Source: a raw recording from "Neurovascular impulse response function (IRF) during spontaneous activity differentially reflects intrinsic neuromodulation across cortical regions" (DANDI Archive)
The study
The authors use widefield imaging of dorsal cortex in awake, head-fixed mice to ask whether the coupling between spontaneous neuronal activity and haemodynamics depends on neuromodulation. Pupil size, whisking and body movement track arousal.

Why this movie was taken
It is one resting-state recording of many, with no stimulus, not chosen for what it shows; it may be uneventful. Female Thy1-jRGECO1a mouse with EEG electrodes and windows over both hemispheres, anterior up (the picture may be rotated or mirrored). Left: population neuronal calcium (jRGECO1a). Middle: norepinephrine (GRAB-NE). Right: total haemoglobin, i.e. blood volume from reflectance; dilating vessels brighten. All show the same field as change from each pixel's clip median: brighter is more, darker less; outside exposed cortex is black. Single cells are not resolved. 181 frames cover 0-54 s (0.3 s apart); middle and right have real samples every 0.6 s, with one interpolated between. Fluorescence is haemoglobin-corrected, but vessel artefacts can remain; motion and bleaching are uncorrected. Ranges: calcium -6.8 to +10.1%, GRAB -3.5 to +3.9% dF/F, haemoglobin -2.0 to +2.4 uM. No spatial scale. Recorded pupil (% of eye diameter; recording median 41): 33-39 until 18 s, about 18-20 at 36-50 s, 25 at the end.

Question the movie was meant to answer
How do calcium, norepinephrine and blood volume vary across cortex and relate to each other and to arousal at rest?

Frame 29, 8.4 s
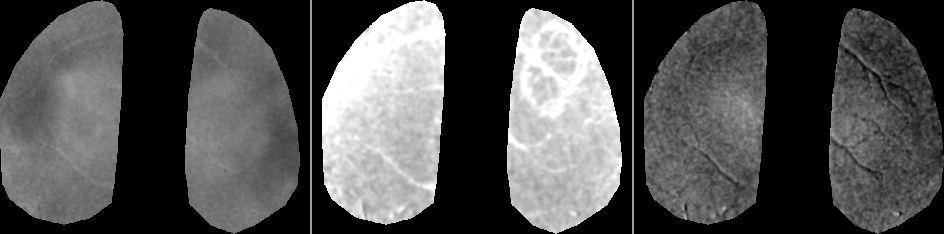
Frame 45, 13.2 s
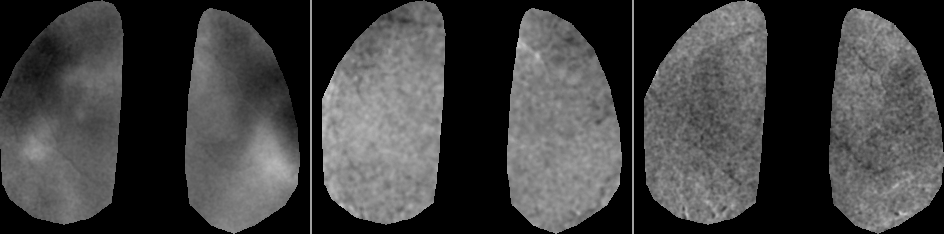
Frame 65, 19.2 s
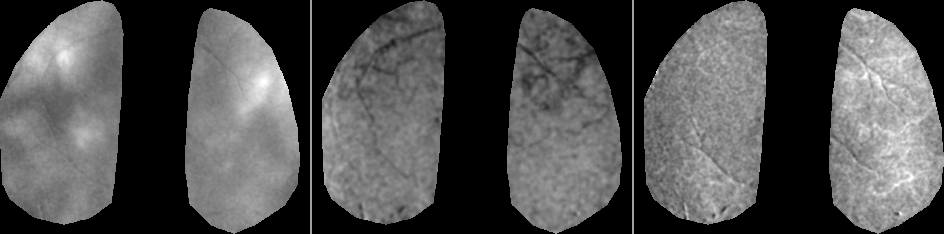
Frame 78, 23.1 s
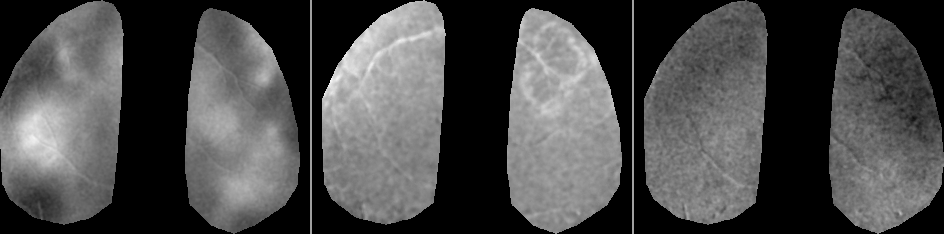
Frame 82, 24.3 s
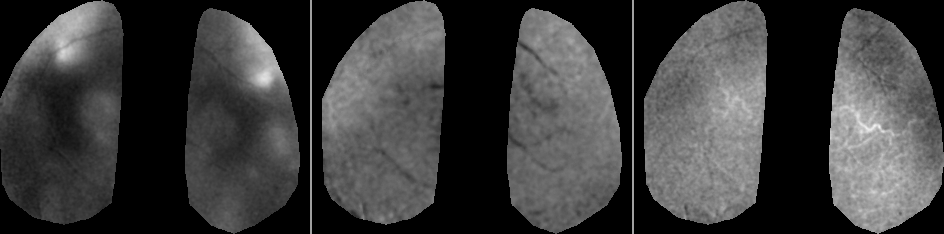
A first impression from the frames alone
GRAB-NE swings look largest on the left, where blood-volume swings are smaller. Seen: the left anterolateral GRAB-NE signal is the brightest region at 8.4 s and among the darkest at 30.6, 36.0 and 49.2 s, while blood swings are generally larger on the right. The notes discuss the blood asymmetry without linking it to an opposite GRAB-NE asymmetry. If blood absorption alone set GRAB-NE, with equal optics and correction, the larger GRAB-NE swing should be on the right. Inferences: the correction may be too weak on the left; reflectance may under-report left dilation; GRAB expression may be stronger there; or norepinephrine signalling may differ regionally. The first two would weaken the idea of poorly reactive left vessels.

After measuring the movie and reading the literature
Left-sided norepinephrine-sensor excess tracks blood absorption
In one mouse the norepinephrine-sensor signal swings more in most of the left hemisphere, where blood volume appears to swing less, but the extra left swing mirrors blood volume moment by moment and nearly vanishes once that is removed, so under-corrected light absorption by blood is the likeliest reason, although raw data would be needed to prove it.

What would decide the cause, namely raw fluorescence and reflectance, baseline expression or a mutant sensor in this mouse, was not available. The asymmetry is seen; its cause is inferred.

The norepinephrine sensor varies more on the left, and haemoglobin less, in 4 of 5 regions of this movie. Across the hemisphere left GRAB varies 1.13 times as much as right (anterolateral 1.25, mid-lateral 1.44) and left haemoglobin 0.65 times (0.44, 0.54). Detrending does not remove it. Anteromedial cortex is the exception; a ring-shaped GRAB feature lies there on the right.

The two sides are largely one signal. Their difference is predicted by haemoglobin in 5 of 5 regions (cross-validated R2 0.70-0.86), while time-shifted haemoglobin does not predict it. With haemoglobin included, the shared signal has a gain of 0.96-1.03, compatible with 1 in 5 of 5 regions, and the SD ratio drops to 0.99-1.08 in whole and lateral cortex. An injected 25% left excess is recovered, so a uniform left norepinephrine excess would have been found. Residual slopes are negative on both sides and steeper on the left in 5 of 5 regions. A motion proxy explains little.

The reader's premise, that absorption should make the larger GRAB swing appear on the right, holds only with equal optics and correction. The first two of the reader's inferences, weak left correction and under-reported left dilation, fit best; stronger expression does not. A correction computed from measured haemoglobin with constants fixed in space, as in a very similar published system, under-corrects wherever reflectance under-reports haemoglobin.

Several results limit this. The implied coefficient is not constant. In the same mouse's other clip, posterior haemoglobin is equal on both sides but slopes still differ. Unit gain fails in some regions of the other EEG clips, and haemoglobin also predicts small side differences, of opposite sign, in the mutant movie. Unit gain does not exclude local norepinephrine that constricts vessels without delay: that simulation fits perfectly, though a 0.6 s delay gives only R2 0.28. Whether left vessels are truly less reactive stays open.

The pattern repeats in 2 of 4 two-hemisphere movies: this mouse again and another EEG mouse. It is absent overall in a non-EEG mouse and in a mutant-sensor mouse. Two mice each way only hint at a preparation effect.

Haemodynamic contamination of widefield GRAB-NE, varying over cortex, is published (PMC12119086); only this left-right case is added. The source article was not found. In this mouse, left-right differences in GRAB-NE amplitude should not be read as norepinephrine without the raw channels.

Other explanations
1. Stronger left NE release, sensor gain or expression (multiplicative): about 4%. Against: gain 0.96-1.03 in 5 of 5 regions; gain-only model is worse (R2 0.91, 0.89, 0.73 against 0.98, 0.97, 0.96 whole, anterolateral, mid-lateral). Baseline fluorescence unavailable.

2. Extra local left NE that quickly constricts left vessels: about 8%. The unit-gain test does NOT exclude it: a simulation with zero delay gives R2 1.00 and gain 1.00. With 0.6 s delay R2 drops to 0.28 and with 1.2 s below 0, against 0.70-0.86 observed. It therefore needs a delay well under 0.6 s (simulated NE was fast; slower NE would relax this). Also against: left Hb swings are smaller, not larger.

3. Truly less reactive left vessels, with fluorescence optics differing as well: about 10-15% for the Hb half; processed maps cannot separate less dilation from under-reported dilation. This overlaps with the best explanation.

4. Motion or focus artefact: about 3%. A motion proxy (frames projected on vessel-map gradients) alone predicts the difference with R2 -0.12 to 0.14, and adding it leaves left slopes almost unchanged. It is a proxy, not registration of raw frames.

5. Noise, drift, clipping or misalignment of panels: under 2%.

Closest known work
Nearest: PMC12119086 (opened, passages read). Same: widefield GRAB-NE1m responses resemble GFP responses; haemodynamic occlusion is heterogeneous over dorsal cortex and regional calibration is advised. Differs: no left-right mismatch in Hb-corrected maps, and no use of one hemisphere as reference for the other. What is left as new is only that case-specific measurement.

PMC11177117 (opened, passages read). Same: near-identical design and Ma-type correction with fixed pathlengths. Differs: GRAB-ACh, crystal skull; residual left/right error not reported in the passages read.

PMC7647397 (opened, passages read). Same: models absorption and scattering in widefield fluorescence, including under vessels. Differs: homogeneous-tissue simulation, no GRAB or hemisphere comparison.

Valley et al. 2020 was seen only as a citation; not opened.

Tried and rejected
- First panel split ignored the 10-px padding beside the dividers; redone with exact panels. A check is used only for interpolation and clipping.
- Vessel-scale GRAB-on-Hb regression was meant to show under-correction but came out positive on both sides (0.45 L, 0.37 R), probably because Hb pixel noise enters the correction; it counts against a simple vessel-scale reading.
- Vessel darkening quantified at the events: clear in GRAB-defined vessels, on both sides and often larger on the right, so it supports blood contamination in general but not the left excess. GRAB-defined vessels were selected by GRAB variance, so their larger change is partly selection.
- Calcium with the same model: lateral slopes -1.35 L / -0.64 R here, but positive in the other EEG clips: uninformative.
- Single dilution factor for left reflectance: no constant coefficient.
- Mutant movie: residual slopes are small and positive (+0.18 L, +0.25 R), inner zones positive and outer zones negative. It shows regional correction error, not error of this sign and size.
- Excerpting and processing: the clip is 54 s of a 600 s recording, decimated to 0.6 s, with clip median subtracted and light smoothing. Decimation can alias fast pulsation, but that, smoothing and median subtraction act alike on both sides. Display scaling is linear and common to both hemispheres. A different excerpt could change the size of the asymmetry; another clip of this mouse kept it. The authors' haemoglobin correction could itself have produced it, which is the favoured reading.

